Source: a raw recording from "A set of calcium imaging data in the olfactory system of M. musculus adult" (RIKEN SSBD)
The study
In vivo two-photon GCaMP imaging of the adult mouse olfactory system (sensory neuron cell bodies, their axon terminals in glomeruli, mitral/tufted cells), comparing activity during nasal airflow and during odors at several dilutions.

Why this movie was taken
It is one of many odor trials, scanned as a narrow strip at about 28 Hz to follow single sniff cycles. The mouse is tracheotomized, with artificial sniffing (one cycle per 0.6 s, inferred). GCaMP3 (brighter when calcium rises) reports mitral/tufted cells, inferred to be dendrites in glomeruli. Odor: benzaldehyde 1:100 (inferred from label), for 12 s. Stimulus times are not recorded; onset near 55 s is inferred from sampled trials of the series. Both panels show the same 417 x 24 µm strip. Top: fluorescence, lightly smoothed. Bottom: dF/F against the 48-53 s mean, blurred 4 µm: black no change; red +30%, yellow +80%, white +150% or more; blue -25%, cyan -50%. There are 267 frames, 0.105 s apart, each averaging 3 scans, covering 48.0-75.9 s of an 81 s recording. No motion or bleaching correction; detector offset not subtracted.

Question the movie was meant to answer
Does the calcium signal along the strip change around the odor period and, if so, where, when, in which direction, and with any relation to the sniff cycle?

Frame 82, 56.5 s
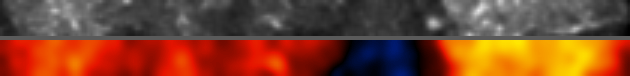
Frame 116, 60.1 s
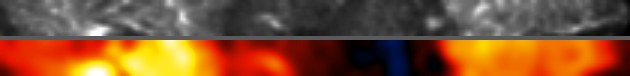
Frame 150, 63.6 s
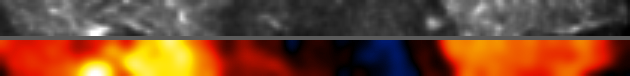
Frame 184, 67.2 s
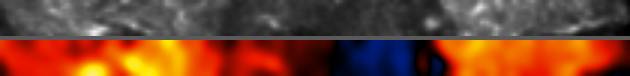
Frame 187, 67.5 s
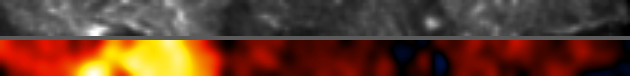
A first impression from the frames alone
Opposite sniff phase appears as early as the second odor sniff and switches to in-phase after odor. Seen: the late tufts are brighter when the early ones are in a trough (63.1, 65.5 s) and dimmer when the early ones crest (62.3, 64.7, 67.1 s). The same ordering is already visible at 56.5 versus 56.7 s, before the late signal is large. By about 69-72 s the weaker cycles of the late tufts crest with, or just after, the distant territory. Established: in other work, bulb output cells take different preferred sniff phases, and inhibition can delay mitral relative to tufted firing. Inference: the odor adds a half-cycle delay, from inhalation-locked inhibition or from a slow sensory input, that goes when early-glomerulus activity goes. The early presence of the antiphase argues that it is not a by-product of calcium saturation. Caution: the small in-phase cycles after odor could be the late glomerulus's own airflow response or light from the neighbour.

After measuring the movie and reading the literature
Slow odor glomerulus pulses opposite to its neighbours
During 12 seconds of odor, one slowly responding spot in a mouse olfactory bulb dimmed at each sniff-linked brightening of a fast-responding neighbour (67 of 67 measured cycles in four trials), and it jumped brighter still when the odor stopped; the cause is untested.

What could not be tested comes first: these movies show output-side calcium only, so they cannot say whether inhibition or sensory input makes the rhythm. One measurement also went against simple inhibition. Larger early crests did not reliably give deeper late dips (r = -0.02, +0.55, -0.53, -0.37 in four trials).

Mitral and tufted cells relay odor from glomeruli, and when in a sniff they are active may carry information. This strip shows two fast-responding territories and, beside the left one, a glomerulus that brightens about a second later. The main claim holds. With artificial sniffing at 1.66 Hz, the core of the late glomerulus crests 160-169 degrees from the right territory during odor in 4 of 4 trials, and it dips at that territory's crest in 67 of 67 measured cycles. The swing is about 7-9% of brightness. Motion, saturation, detector sag and the three-scan averaging do not produce it, and neighbour light has the wrong sign.

Two parts need trimming. In this movie the antiphase is clear from the third odor sniff, not the second; it is present at the second in the other 3 trials. It still precedes the large response, so saturation is not needed. The post-odor 'switch to in-phase' is mainly a loss of antiphase. The core's cycling is then weak, above the off-frequency level in 3 of 4 trials, and its phase depends on which background is subtracted. The right flank and bright tuft do run close to the right territory, but that territory has itself moved by about 100 degrees, and the flank was already airflow-locked before odor. The core had hardly any rhythm before odor, so 'the odor adds a half-cycle delay' has no starting phase.

The most informative feature was not in the claim. At odor end, as the early territories fall, the late glomerulus rises above its last crests in 4 of 4 trials, until 1.6-3.5 s after the last early crest. Delayed excitation shaped like the early signals predicts the phase but half the amplitude and no step. Negative kernels recover the amplitude but less than half of the step, and fit trial 2 slightly worse.

My reading, about 50%, is slow excitation cut each sniff by inhibition linked to the early glomeruli. Sensory neurons blocked at each inhalation and rebounding afterwards is nearly as likely, about 38% (PMC8059884; PMC8578712). The nearest paper opened, PMC12236928, reports early glomeruli suppressing late ones; what remains is the sustained inversion with an offset step, in one glomerulus of one field. The probable source paper, on phase coding, could not be opened and may plot the phase.

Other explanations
1. Sensory-level cause, about 38%: receptor neurons of this glomerulus are blocked, desensitised or inhibited at each inhalation of strong odor, recover between sniffs and rebound afterwards. FOR: input to mitral/tufted cells itself shows slow and suppressive dynamics (PMC8059884), and blocking circuit excitation hardly changes its inhalation timing (PMC8578712); it needs no cycle-by-cycle coupling to the early glomeruli, which was not found. AGAINST: nothing here excludes it, nothing here shows it.

2. Fixed delay of purely excitatory input, about 9%. FOR: phase fitted to within 8 deg. AGAINST: no rise at odor end and half the amplitude. A separate slow drive not shaped like the early signals could still supply the step.

3. Saturation, neighbour light, detector sag, motion, averaging or display, together about 3%. Saturation flattens but does not invert; neighbour light has the wrong sign; the rest are contradicted by checks.

4. For post-odor cycles only: right-flank airflow response or mixed neuropil, about 65%. FOR: the flank was airflow-locked before odor, and the core's post-odor phase depends on the template subtracted.

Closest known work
NEAREST: PMC12236928 (opened at keywords). Same: glomeruli activated early in a sniff suppress mitral/tufted cells of later ones, for more than 180 ms, with odor labelled BNZ. Differs, and left as new: sustained antiphase over a 12 s odor in one glomerulus together with an upward step at odor end; not seen in the passages returned.

PMC6597857 (opened): artificial inhalation; inhalation-linked suppression in 9% of mitral and 2% of superficial tufted responses; suggests feedforward inhibition behind long latencies. Single-inhalation averages.

PMC8059884 (opened) and PMC8578712 (opened): slow or suppressive patterns largely present in glutamate input. Support the sensory rival.

PMC7378796 (opened): mitral and tufted cells lock differently to the sniff without odor. Same kind of phase divergence, not odor-induced.

PMC6367436 (opened): lateral inhibition is scarce and differs with respiration phase; spikes.

PMC6397952 (opened): mitral/tufted cells responding to concentration decreases; resembles the offset step.

PMC7335155 (opened): odor antagonism in sensory neurons; no offset data seen.

PMC11908152 (opened): non-monotonic mitral/tufted glomeruli; amplitude, not phase.

PMC3610170 (opened), PMC4672005 (opened): nothing matching in passages returned.

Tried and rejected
- Cycle-by-cycle coupling of early crest height to late dip depth: inconsistent, r = -0.02, +0.55, -0.53, -0.37. Counts against simple graded inhibition.
- Neuropil subtraction with three templates at two weights: odor antiphase survives; post-odor phase does not.
- Antiphase at the second sniff in the main movie: not clear.
- Post-odor in-phase switch of the whole glomerulus: rejected.
- Excitation-only model: phase right, amplitude and step wrong; signed model better but incomplete, worse R2 in trial 2.
- Detector sag, motion, duplicates, saturation, scan averaging: rejected.
- Source paper searches: not found.

